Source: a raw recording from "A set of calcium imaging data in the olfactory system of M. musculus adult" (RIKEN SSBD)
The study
The authors use in vivo two-photon GCaMP imaging in adult mice to compare activity during nasal airflow (natural breathing, artificial sniffing or continuous flow) and during odors at several dilutions, in sensory neurons, their axon terminals, and mitral/tufted cells.

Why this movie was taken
It is one trial of many, a narrow strip scanned fast (about 28 Hz) to follow single sniff cycles. It shows olfactory bulb glomeruli; that the signal is from mitral/tufted cell dendrites is inferred. The GCaMP variant is not recorded. Odor: benzaldehyde 1:2000 (inferred from the label 'bz2000'). Artificial sniffing, one cycle per 0.6 s (inferred). Both panels show the same 493 x 24 µm strip. Top: fluorescence, gray, lightly smoothed. Bottom: dF/F against the mean of 36-41 s, blurred by 4 µm: black no change, red +30%, yellow +80%, white +150% or more, blue -25%, cyan -50%. 265 frames, 0.105 s apart, each the mean of 3 scans, from 36.0 to 63.8 s of a 70 s recording. Stimulus times are not recorded; onset near 43 s is inferred from sampled trials of the series. No stimulus or breathing trace; no motion or bleaching correction; detector offset not subtracted.

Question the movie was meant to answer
Does the calcium signal change around the odor period, and if so where in the strip, when, and with any relation to the sniff cycle?

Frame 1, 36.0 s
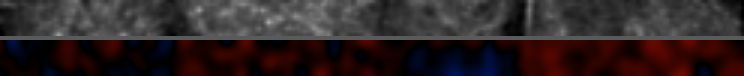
The strip crosses the glomerular layer of the olfactory bulb, where axons of sensory neurons expressing the same odorant receptor converge on the dendritic tufts of mitral and tufted cells. Four or five patches of mottled neuropil, roughly 60 to 125 µm wide and split by darker gaps, are probably separate glomeruli. The gaps may hold vessels or unlabelled juxtaglomerular cells. GCaMP here probably sits in mitral/tufted dendrites, so its brightness would follow calcium entering through glutamate receptors and voltage-gated channels when sensory axons drive the tufts, with periglomerular and short-axon cells supplying inhibition.

In other work, airflow alone can activate sensory neurons mechanically, so each artificial sniff may already pace some glomeruli. Benzaldehyde will test whether odor raises, lowers or re-times that activity, glomerulus by glomerulus.

At present the dendrites are in their pre-odor state, with every patch close to its own baseline. The glomerulus just before the sharpest dark gap lies slightly below its mean, while the tissue beyond the gap lies modestly above it. That split could mean neighbouring glomeruli are at different points of their sniff-driven rhythm, but slow drift or noise would look the same in one frame; only repetition about every 0.6 s would support the rhythm.

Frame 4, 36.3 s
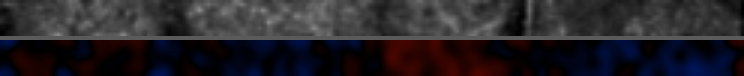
The dendritic tufts in the glomerulus just before the sharp gap took in calcium together. Their GCaMP signal sank further below the mean for about 0.2 s, then rose above it within roughly 0.1 s, across the patch and up to its borders. Such a fast, glomerulus-wide rise probably reflects a synchronous volley from sensory axons sharing one receptor, amplified by coupling and glutamate spillover among the tufts.

Beyond the gap, the dendrites did the reverse, slipping over about 0.3 s from modestly above to slightly below their mean, probably as calcium was cleared after an earlier input. The wide glomerulus in the middle of the first half changed little.

Slow drift, raised earlier, cannot explain a swing this quick. Whole-tissue motion fits poorly with neighbours moving oppositely while their structures stay in place. Sniff pacing at different phases is now more plausible, and before the inferred odor onset would point to airflow, but less than one cycle has passed.

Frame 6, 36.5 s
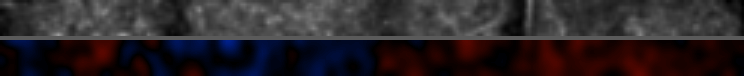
The tufts beyond the sharp gap have now taken in calcium too, about 0.1 s after the glomerulus just before it. Their GCaMP signal climbed from slightly below to modestly above the mean, with the far end of the strip turning up last, while the leading glomerulus peaked and was already partly back down. So the opposite movement I described earlier looks more like a lag than true opposition. A short delay like this could arise if the two sets of sensory axons fire at different points of the same inhalation, or if local inhibition holds one glomerulus back longer.

The tissue beyond the gap returned to its raised state after roughly 0.5 s, near the inferred 0.6 s sniff, but one return is not yet a rhythm.

The wide glomerulus sank slightly below its mean as its neighbours rose. Short-axon or periglomerular inhibition could do that, as could simple calcium clearance from an earlier phase; the dip is small. The first glomerulus looks patchy in any one frame, but its average rose from about 3% below its mean to 4% above and peaked together with the leader, so it may be receiving a weaker version of the same input.

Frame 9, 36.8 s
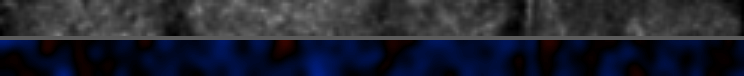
The tufts across the strip are emptying of calcium between inputs, and they do so in the order they filled. In the glomerulus just before the sharp gap, the GCaMP signal fell below its mean within 0.1 s, bottomed about 0.2 s into the interval and is now climbing back. Beyond the gap the dendrites stayed raised about 0.1 s longer, then slipped to or slightly below their mean. Pumps and buffers are probably clearing calcium as sensory input pauses, perhaps helped by periglomerular inhibition. A level below the mean needs no active suppression, because the mean includes the peaks.

The leading glomerulus's two low points lie roughly 0.5 to 0.6 s apart, and the lag survived the fall, which strengthens sniff pacing, though one repeat is thin evidence. Common tissue motion would not easily preserve that stagger.

The wide glomerulus stayed slightly low even as its neighbours fell, which weakens my earlier suggestion that they were inhibiting it.

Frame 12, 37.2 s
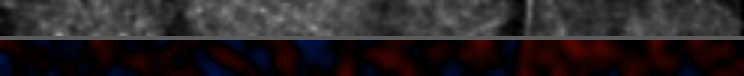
The dendritic tufts just before the sharp gap have filled with calcium again, about 0.6 s after their last rise, so their activity now repeats at the inferred sniff interval. Their GCaMP signal went from below to above the mean in about 0.1 s, held for another 0.1 s, then fell most of the way back. Beyond the gap, the tufts hovered near their mean during that first rise, joined about 0.1 s later, and are still modestly raised while the leader empties. The same order in two cycles makes a fixed sniff-phase difference between glomeruli more likely, probably set by when their sensory axons fire or by local inhibition. If no odor is present yet, airflow is the likely drive, though background odor could do the same.

The first glomerulus rose again with the leader, only to about 3% above its mean but across the whole patch, then settled. A second small crest in step with its neighbour suggests that it is paced by the same inhalations, with weaker sensory drive. The wide glomerulus only drifted from slightly low to near its mean, with no clear pulse, which suggests its receptor input is little driven by these sniffs.

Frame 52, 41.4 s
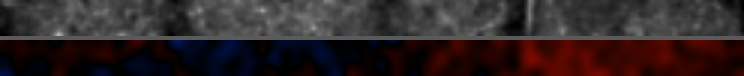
The tufts are still paced by a rhythm consistent with sniffing, about 4 s later and before the inferred odor onset, so airflow or background odor remains the likely drive. The glomerulus just before the sharp gap fills and empties as a unit, its GCaMP signal swinging from about 10% below to 10% above its mean every 0.6 s. Tufts beyond the gap still trail by about 0.1 s, and now stay raised while the leader is nearly back to its mean. Their latest calcium rise reached 7-10%, about twice the one before, which suggests sensory input or local inhibition varies from sniff to sniff.

The first glomerulus keeps pulsing as a whole in step with the leader, with swings less than half as large, so the shallow pacing I suspected has held through every cycle since the start.

The wide glomerulus drifts slowly instead. It crested about 8% above its mean near 39.6 s and has since spent a second or more slightly below it, with at most a faint ripple. Its receptor input is probably little driven here. A slow fluctuation in background input, or noise, explains the present small deficit better than bleaching, since the signal rose first.

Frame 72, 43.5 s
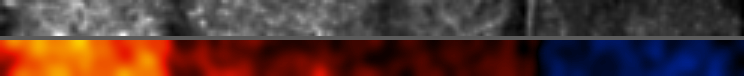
The first glomerulus has switched from shallow pacing to a strong response, probably because benzaldehyde has reached sensory neurons whose receptor binds it. Its tufts were near their mean at 43.2-43.3 s, but within about 0.2 s GCaMP climbed to roughly 50% above it on average, and to 60% or more in the brightest parts. The whole patch rose together and stopped at the dark gap, as expected if one receptor's axons recruit the tufts, probably with help from spillover and electrical coupling. The timing fits the inferred odor onset, but one surge cannot exclude a spontaneous burst.

The surge began while the glomerulus just before the sharp gap was at its trough; that glomerulus is only now climbing, still about 0.6 s after its last rise. The first glomerulus, which had pulsed in step with it, has therefore moved about 0.1 s ahead of their shared rhythm, perhaps because odor drives its axons earlier in the inhalation.

Beyond the sharp gap, the tufts barely rose last cycle and are low again; early lateral inhibition is possible, but they were already low before the surge. The wide glomerulus gained only slightly.

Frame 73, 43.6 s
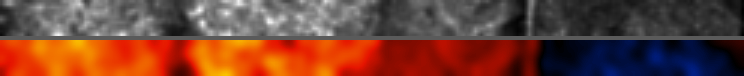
The wide glomerulus has now joined the response. Its tufts, which showed almost no sniff pacing before, raised their GCaMP signal from about 10% to roughly 45% above the mean within about 0.1 s. The whole patch filled together, and the rise drops off sharply at the border with the next glomerulus, so its own receptor's axons are probably firing to benzaldehyde. Weak drive by plain airflow evidently did not predict weak drive by odor.

It followed the first glomerulus by about 0.2-0.3 s, while that one has already eased from its peak to about 45%. Lower receptor affinity or stronger early periglomerular inhibition could cause such a lag. Glutamate release onto mitral/tufted dendrites also starts at latencies that differ between glomeruli by tens to more than 100 ms in other work [PMC8059884]. Two strong recruitments in one cycle near the inferred onset make a spontaneous burst less likely.

The glomerulus before the sharp gap has climbed to about 18%, on its usual beat but above every earlier crest, which reached at most about 13%. So this sniff drives it harder too, through weak benzaldehyde binding or a change in airflow as the odor is switched in. Beyond the gap, the tufts remain slightly low but no lower, so lateral inhibition there is still unproven.

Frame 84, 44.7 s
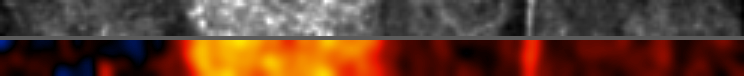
The two benzaldehyde-responsive glomeruli now part ways. In the wide one, GCaMP tripled from about 45% to at least 135% above the mean by 43.8-43.9 s, then fell, with a shoulder near 44.3 s, to roughly 60%. The first glomerulus was already fading; it was within about 5% of its mean by 44.4 s and is now flat. Since calcium and indicator cleared faster there, the wide glomerulus's slower fall probably reflects continued axonal or recurrent dendritic drive. The first one failed to surge, or even pulse, on the next sniff. Its axons may have adapted or been inhibited by periglomerular cells; in other work, suppressed mitral/tufted calcium nearly always came with reduced glutamate input [PMC8059884].

The glomerulus before the gap responded briefly: it peaked at about 24% at 43.7 s, stayed above its mean through the next crest at 44.1 s, then resumed normal swings with a trough near 10% below by 44.5 s.

Beyond the gap, the tufts have now been recruited. They sat at or below their mean until 44.1 s, then rose to about 25% at 44.4 s, more than twice any crest before odor, and have eased to about 10%. Coming a second after the first glomerulus, this suggests weaker receptor binding, delayed odor build-up or inhibition that has just lifted. It followed the leader's crest by 0.3 s, longer than the old 0.1 s lag.

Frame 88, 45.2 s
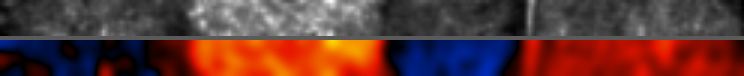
The tufts beyond the sharp gap keep responding on each sniff. Their GCaMP signal rose together from about 10% to 25-28% above the mean by 45.0-45.1 s, then began to ease. This crest slightly exceeds the one at 44.4 s, and the trough between them stayed about 10% up, so benzaldehyde seems to be building a raised level there sniff by sniff, as facilitating input or fading inhibition could do.

The glomerulus before the gap crested about 7% above its mean, then sank to roughly 10% below it. That trough is no deeper than before odor, so no added inhibition is needed to explain it. Its troughs remain about 0.6 s apart, so sniff pacing persists. Its neighbour again peaks about 0.3 s later, where before odor the lag was about 0.1 s. Odor may have delayed the axons or slowed the tufts beyond the gap, but neither is shown.

The wide glomerulus held near 55-60%, cresting slightly at 45.0 s before falling to about 43%, perhaps a sniff ripple on lasting drive. The first stays close to its mean, still without a second surge.

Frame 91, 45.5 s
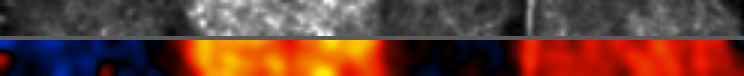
The tufts beyond the sharp gap now empty and refill around a raised calcium level. Their GCaMP signal fell to about 13% above the mean at 45.3 s, then climbed back to 23-29% by 45.5 s, some 0.4 s after its last peak. Sniff-timed input therefore seems to ride on a lasting elevation, which fits gradual benzaldehyde recruitment better than a single large sniff response, though drift could contribute.

The glomerulus before the gap refilled within 0.1-0.2 s of its trough, but reached only about 5% above its mean before slipping back. Its rise came about 0.2 s before its neighbour's, so the longer lag holds for another sniff. Its crest is about half the usual pre-odor one, which could reflect inhibition recruited by the active glomeruli, or ordinary sniff-to-sniff variation.

The wide glomerulus brightened from about 42% to 54% as the tufts beyond the gap refilled, and this time across the patch, which strengthens the idea of a sniff ripple on sustained drive. The first glomerulus has slipped to about 6% below its mean, missing another sniff, consistent with adaptation or presynaptic inhibition.

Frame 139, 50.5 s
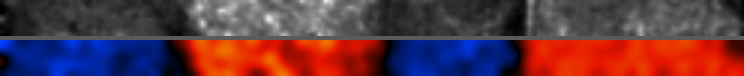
Some five seconds later, benzaldehyde's effects have settled into lasting, opposite states. The first glomerulus sank to about 14% below its mean by 47 s and has stayed there, flat across sniffs. That is well below even its pre-odor troughs, about 5% low, so its tufts have lost both the airflow pulses and part of their resting calcium. Its axons may be adapted, silenced by prolonged depolarization or presynaptically inhibited; direct inhibition of the tufts is possible too. Bleaching fits poorly, since a steady signal loss would not remove the pulses and neighbours stay raised.

The wide glomerulus has eased to roughly 35% above its mean, but swings by about 20% with each sniff, between about 24% and 45% in the latest cycles. Phasic input therefore rides on sustained drive. Beyond the sharp gap, the tufts swing between about 20% and 40%, which favours lasting recruitment.

The glomerulus before the gap still cycles every 0.6 s with nearly its old swing, but shifted down a few percent, cresting 5-6% above the mean and troughing 13-14% below. The tufts beyond the gap peak about 0.25-0.3 s after it on each sniff, against about 0.1 s before odor, and the wide glomerulus about 0.15 s after it. Odor-altered axon timing, slower tuft responses or inhibition could cause this shift.

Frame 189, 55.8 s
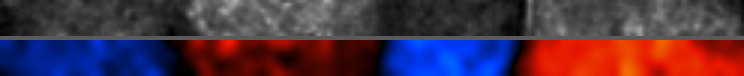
The benzaldehyde response is now collapsing in the wide glomerulus. Its sustained level had eased to about 25% with shallower sniff swings. Its tufts filled once more, from about 18% to 35% above the mean by 55.1 s, then emptied to 10% with only a brief shoulder where the next crest was due. An ending odor would remove the sustained and phasic drive together; adaptation seems less likely for so abrupt a change after 11 s of slow decline.

The glomerulus before the sharp gap crested about 5% above its mean at 55.0 s, then kept losing calcium, and by 55.5 s it was lower than in any earlier trough. It now lies about 23% below the mean, and the refill due near 55.5 s did not come. A skipped sniff is unlikely, because the tufts beyond the gap kept cycling, peaking at 55.2 s and again, at 33-36%, at 55.7 s. The sensory input to this glomerulus, or its tufts, has therefore been suppressed, and the coincidence with the wide glomerulus's fall suggests a response to odor offset. Off-responsive interneurons exist in the glomerular layer in other work [PMC3578271], and could inhibit it, but nothing here reports them.

Beyond the gap, the first of those peaks came about 0.2 s after the leader's last crest, near the lag seen during the odor. The first glomerulus stays about 14% low and flat, as before.

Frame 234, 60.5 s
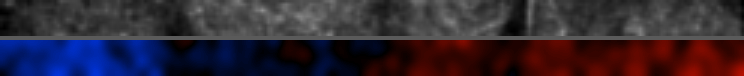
The glomeruli have largely left the benzaldehyde state, but at different speeds, probably because the odor has ended. The wide glomerulus reached its mean by about 56.4 s and has no clear sniff ripple, much as before odor.

The glomerulus before the sharp gap did not merely miss one beat. Its tufts stayed 20-26% below the mean, with only faint pulses, until about 57.3 s. They then regained their swing sniff by sniff, cresting at -12%, -7%, 0%, +5% and +10% by 59.8 s, and now cycle between about 10% below and 12% above. A suppression that outlasts the wide glomerulus's response and lifts gradually fits inhibition or reduced axonal release after odor offset, relieved over about 4 s. Beyond the gap, the tufts held 20-35% until about 57.1 s, more than a second after the wide glomerulus had emptied, then dropped to about 10% within a second. Recovery of the leader began as they dropped, so inhibition from them is possible, though they were active all through the odor without silencing it. They now swing between about 3% and 12%, some 0.15 s behind the leader, so the lag is again close to its pre-odor value.

The first glomerulus remains flat and about 13% low. Its neighbours are back near baseline and its own pulses are missing, which favours lasting loss of input or inhibition over bleaching.

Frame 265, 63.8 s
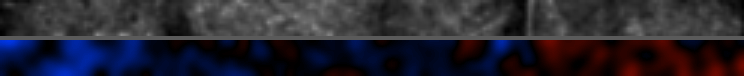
The glomeruli end the movie in a state close to the one before benzaldehyde, with sniff-timed input again the main drive. In the glomerulus before the sharp gap, the tufts filled to about 16% above the mean near 62.8 s, emptied to 6% below by 63.2 s, refilled to about 16% by 63.4 s, and have just emptied to slightly below it. These crests exceed its usual 10% before odor, so its suppression has given way to a slight rebound. Beyond the gap, the tufts peaked at about 63.0 and 63.6 s, some 0.15 s behind, and sank almost to the mean beforehand, so little of their odor-period elevation remains. The return of a short lag supports reversible re-timing by odor.

The wide glomerulus stays near or slightly below its mean; its faint rise with the leader's last crest is too small to establish pacing.

The first glomerulus has begun to recover, from about 13% to 8-10% below its mean over the last second or so, and the rise carries a faint ripple of about 2%, too small to be sure of as sniff pacing. Recovery some 20 s after its surge argues against bleaching, which would not reverse. Lasting axonal adaptation or presynaptic inhibition that is starting to lift fits better, though this movie cannot separate them and a small focus change remains possible.

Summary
Each glomerulus pools sensory axons expressing one odorant receptor onto mitral/tufted dendrites, the inferred source of the GCaMP signal. Before odor (36.0-43.2 s), the glomerulus before the sharp gap filled and emptied with calcium every 0.6 s, swinging about 20%. The first glomerulus pulsed in step with it at 8%, the tufts beyond the gap followed 0.1 s later at about 10%, and the wide one was nearly silent. From about 43.3 s, probably as benzaldehyde arrived, the first glomerulus rose about 50%, then the wide one reached at least 135% by 43.8 s. The one before the gap briefly reached 24%, and the tufts beyond it joined only at 44.3 s. The first was back to its mean by about 44.8 s, then lost its pulses and sank 14% below. The wide one stayed raised with sniff ripples, and the tufts beyond the gap swung between about 20% and 40%. At 55.2-56.4 s the wide response collapsed, most likely because the odor ended. The glomerulus before the gap was then suppressed to about 25% below its mean and recovered sniff by sniff over about 4 s, while the tufts beyond the gap stayed raised until 57.1 s. By 60-64 s the earlier rhythm had largely returned, but the first glomerulus had only begun to recover.

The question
The movie answers partly. Calcium clearly changes around the inferred odor period, and differently in each glomerulus. The 43.6 s frame shows the first and wide glomeruli recruited. The 50.5 s frame shows the wide one and the tufts beyond the gap raised and the first low. The 55.8 s frame shows the suppression before the gap, and the 63.8 s frame shows most of this gone. The kymograph places the wide response at about 43.5-56 s. Rhythm near 0.6 s is plain before the gap throughout except at 55.3-57.3 s, and rides on the odor response in the wide glomerulus and beyond the gap. In a separate trial of the same strip with increased airflow and no named odor, the wide glomerulus barely responded, the first kept its pulses, and the other two rose at once. That makes the wide response and the first's silencing likely odor effects, while an airflow change could contribute to the brief rise before the gap. Without breathing or odor traces, sniff phase and true odor latency cannot be assigned, and one trial of each kind cannot show reliability. Sizes are underestimates if the detector offset is positive.

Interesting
1. The first glomerulus surged once, then stayed flat and about 14% low for some 16 s before starting to recover. Lasting receptor adaptation, axonal silencing or presynaptic inhibition could do this; in other work suppressed mitral/tufted calcium usually came with reduced glutamate input [PMC8059884]. Bleaching is unlikely, because the pulses vanished, the signal began to return, and the airflow trial shows no such loss. Test: axon-terminal calcium and glutamate imaging, with GABA-B block and lower dilutions.

2. The glomerulus before the gap was silenced when the odor response ended, not while it lasted. Its neighbour beyond the gap kept cycling, so a missed sniff cannot explain it. The airflow trial shows a far smaller dip at that time. Offset-driven inhibition or reduced axonal release are both possible, with moderate confidence that the event is odor-related. Test: vary odor duration and see whether the dip follows offset, and image periglomerular cells.

3. The lag between the glomeruli flanking the sharp gap was about 0.1 s before odor, 0.25 s throughout it and 0.15 s afterwards, but stayed near 0.1 s in the airflow trial. Odor may re-time axons or inhibition, or slow the tufts' response. Confidence is moderate: the shift held over many cycles but in one trial. Test: sniff-triggered averages of the unaveraged scans across repeats and dilutions.

4. The wide glomerulus, barely paced by airflow even when airflow was increased, gave the largest odor response, so mechanical and odor sensitivity may be separable. Confidence is moderate, though dF/F depends on baseline and uncorrected offset. Test: vary airflow and benzaldehyde concentration independently, imaging the axons of the same glomeruli.

